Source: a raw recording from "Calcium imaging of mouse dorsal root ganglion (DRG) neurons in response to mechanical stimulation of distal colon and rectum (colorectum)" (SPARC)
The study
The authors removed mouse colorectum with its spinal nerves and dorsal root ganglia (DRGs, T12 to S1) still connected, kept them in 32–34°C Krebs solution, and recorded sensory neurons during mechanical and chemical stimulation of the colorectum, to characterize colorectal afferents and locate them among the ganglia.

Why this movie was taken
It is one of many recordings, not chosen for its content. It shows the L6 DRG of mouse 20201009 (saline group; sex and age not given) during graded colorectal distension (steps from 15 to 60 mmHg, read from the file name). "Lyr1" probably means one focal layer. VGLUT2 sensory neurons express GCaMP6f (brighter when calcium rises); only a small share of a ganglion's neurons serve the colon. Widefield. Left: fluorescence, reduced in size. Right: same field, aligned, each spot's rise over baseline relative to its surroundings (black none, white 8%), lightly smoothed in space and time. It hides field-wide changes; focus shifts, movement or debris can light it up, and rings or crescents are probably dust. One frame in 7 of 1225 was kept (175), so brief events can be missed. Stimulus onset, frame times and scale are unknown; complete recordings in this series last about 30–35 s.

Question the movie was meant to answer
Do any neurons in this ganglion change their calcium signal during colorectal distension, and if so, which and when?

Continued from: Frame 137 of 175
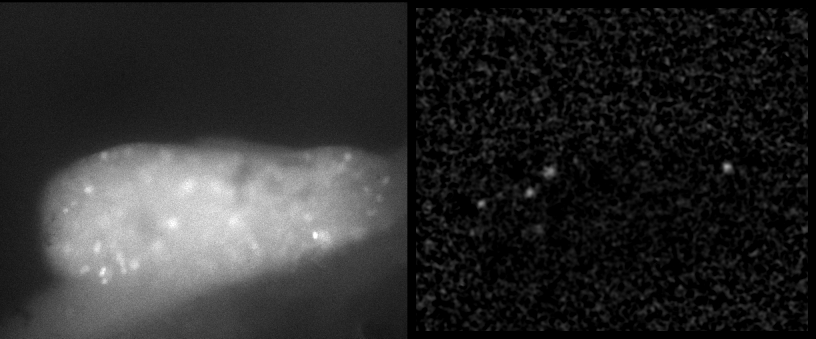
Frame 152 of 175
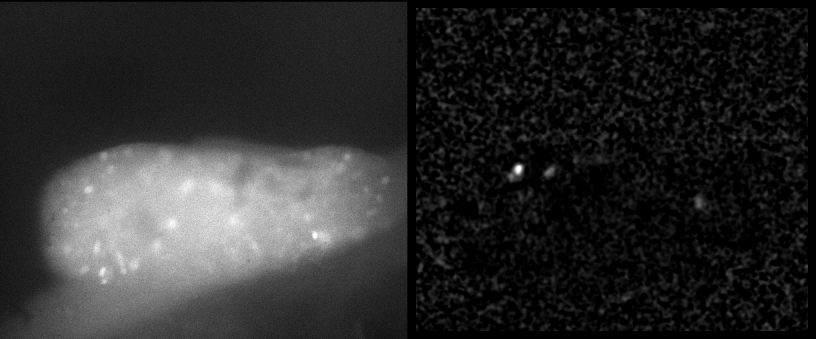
One neuron in the far half of the ganglion starts a strong new response after its neighbours have mostly wound down, over probably about 2.7 s. It is undetectable for most of the interval, then climbs to near the display ceiling within three to five sampled frames, as expected when a spike train drives calcium in faster than it is cleared. A dimmer spot touches it, so it is the once-dominant neuron with its companion, active again.

The neuron near the edge cell that flared alone fades within several frames, so its sudden onset was a brief burst. The inner far-end neuron drops away unevenly. The small soma seems to spread into an irregular smudge because a second, dimmer cell brightens right beside it; both then fade. The broad patch weakens, then recovers.

Toward the opposite end, a blurred spot emerges midway and slowly strengthens, possibly a deep neuron. The ganglion shows no new displacement and stays near its resting position, so movement is an unlikely cause of these rises. The once-dominant neuron responded around each earlier shift, but this time fires without one. That fits an after-discharge, intermittent bursting or a local colonic contraction better than another pressure step.

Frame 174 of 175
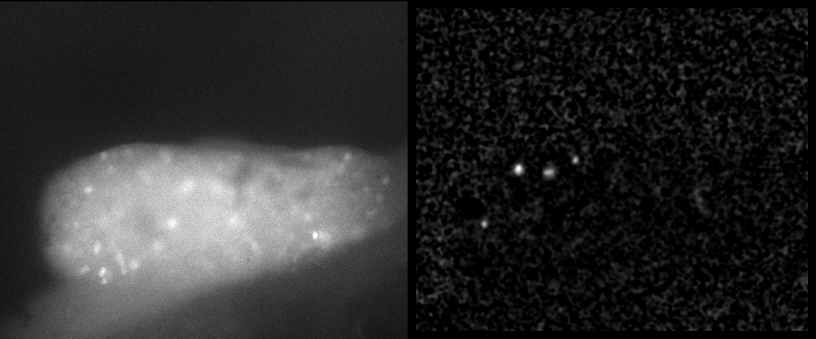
The once-dominant neuron sustains its response almost to the end of the recording, probably about 4 s. It dips slightly early on but stays bright, far longer than GCaMP6f decay after one burst would allow, so continued spiking is the simplest explanation. I leaned on intermittent bursting too soon: this episode is a plateau. Its touching companion is lost early, while the broader, probably deep soma beside it persists with some fluctuation.

Two compact spots join gradually. One, on the upper-margin side, flickers but ends at its clearest; the other, toward the far end, strengthens more steadily. Both could be neurons with low-rate firing, perhaps cells active earlier. Another spot appears only briefly and does not count.

The blurred spot at the opposite end fades into a faint crescent, so I no longer favour a deep neuron there. The ganglion stays close to its resting position throughout, unlike during the earlier shifts that probably accompanied pressure steps. If displacement tracks pressure, this is firing without held distension, such as after-discharge, spontaneous activity or contraction too weak to move the ganglion.

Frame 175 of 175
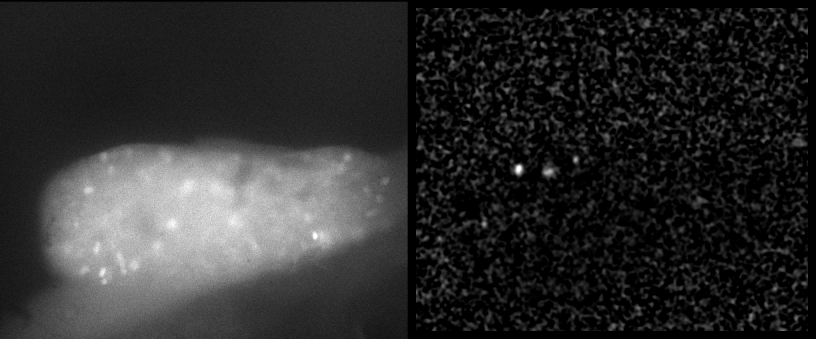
The ganglion ends its recording with the late active set still firing, or not yet cleared: over this last sampled step, probably about 0.2 s, no neuron clearly starts or stops. The once-dominant neuron keeps its plateau, and the broad, probably deep soma and the compact spot on the upper-margin side persist with little change. The spot toward the far end dims somewhat into a noisier background. One step cannot separate slowed spiking from noise, which coarsens across the whole map here, probably because time smoothing has fewer frames to average at the end. The faint crescent at the opposite end is lost in it too.

Because the plateau is cut off, its decay cannot be compared with the earlier ones. Overall, a small set of neurons changed calcium repeatedly, with many onsets clustered at four successively larger ganglion displacements and many declines near their ends. That is what distension-sensitive afferents would do if each displacement marks a pressure step. The late plateau lies outside this pattern. Pressure was not recorded, so distension remains the likely but unproven cause, and colonic origin is not shown.

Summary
Colonic distension can open mechanically gated channels in sensory endings; spikes then travel to L6 DRG somata, where calcium entry brightens GCaMP6f. Times assume a complete 30–35 s recording.

The ganglion itself moves in four successively larger displacements, from about a fifth of a soma's width to about a full one. They begin near frames 20, 42, 85 and 106; it moves back at about 65–70, 98 and 130–131, but not between the first two. Far-half neurons rise at 21–26, 42–45 and 86–89, and fall nearly silent by 74–84 and mostly by 102–106. The fourth displacement adds neurons at both ends, which mostly fade by 137. One neuron rises at 148–152 and stays high to the end, with no displacement.

Positions separate cells that are easily confused. Three different neurons lie between the edge cell and mid-ganglion: one strong in frame 1 and again at 124 and 137, one at 66 and 98, one at 108–121. The once-dominant far-half neuron responds around all four displacements and is also the final plateau cell.

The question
Yes for calcium changes, and probably for distension. Compact, soma-sized signals rise and fall, mainly in the far half of the ganglion and near the edge cell (frames 21–26, 42–66, 86–102, 106–137). Their opposite trends while the ganglion is held displaced (113, 121) argue against movement alone. Of 53 onsets in 18 responding spots, 29 fall within about 1.5 s of a displacement starting, against about 11 expected by chance. Earlier work from a similar preparation used 5 s steps of 15, 30, 45 and 60 mmHg [PMC6513768]. Staircase displacements also appear in another focal layer of this ganglion at mostly similar frames and in an S1 recording labelled probable distension, but not in two shear recordings, so they probably mark the pressure steps. That is indirect: pressure was not recorded, some cells were raised from the start, the late plateau has no step, and colonic origin is untested. Weak patches and outlines that follow the displacement are unreliable.

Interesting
1. Neurons differ in which step engages them. The once-dominant cell joins at all four, a small deep soma first at the third, and a second far-end neuron only at the fourth. This resembles low- and high-threshold muscular afferents, both known in L6 [PMC6513768]. Moderate confidence, from one run. Test with recorded pressure, repeated and shuffled steps, and colonic retrograde tracing.

2. Several neurons fall while the ganglion stays displaced (the far-end cell at 58–64 and 93–98), whereas others hold until it returns (the inner far-end cell at 108–131). Rapid and slow adaptation would explain this better than movement. Coupling through satellite glia, increased after colonic inflammation [PMC4602093], could also spread activity, but this is a saline animal. Moderate confidence. Test with single-fibre recording, nerve block and a gap-junction blocker.

3. The final plateau begins about 3 s after the last return. After-discharge, spontaneous firing or a contraction could each cause it. Low confidence. Test with longer recordings, unstimulated controls and a smooth-muscle relaxant.

4. Most bright resting somata stay dark in the map, while several responders are dim at rest. Resting brightness may reflect expression, depth or poor health rather than activity. Fairly sure, though the map favours fractional change in dim cells. Test with a high-potassium challenge and a viability dye.

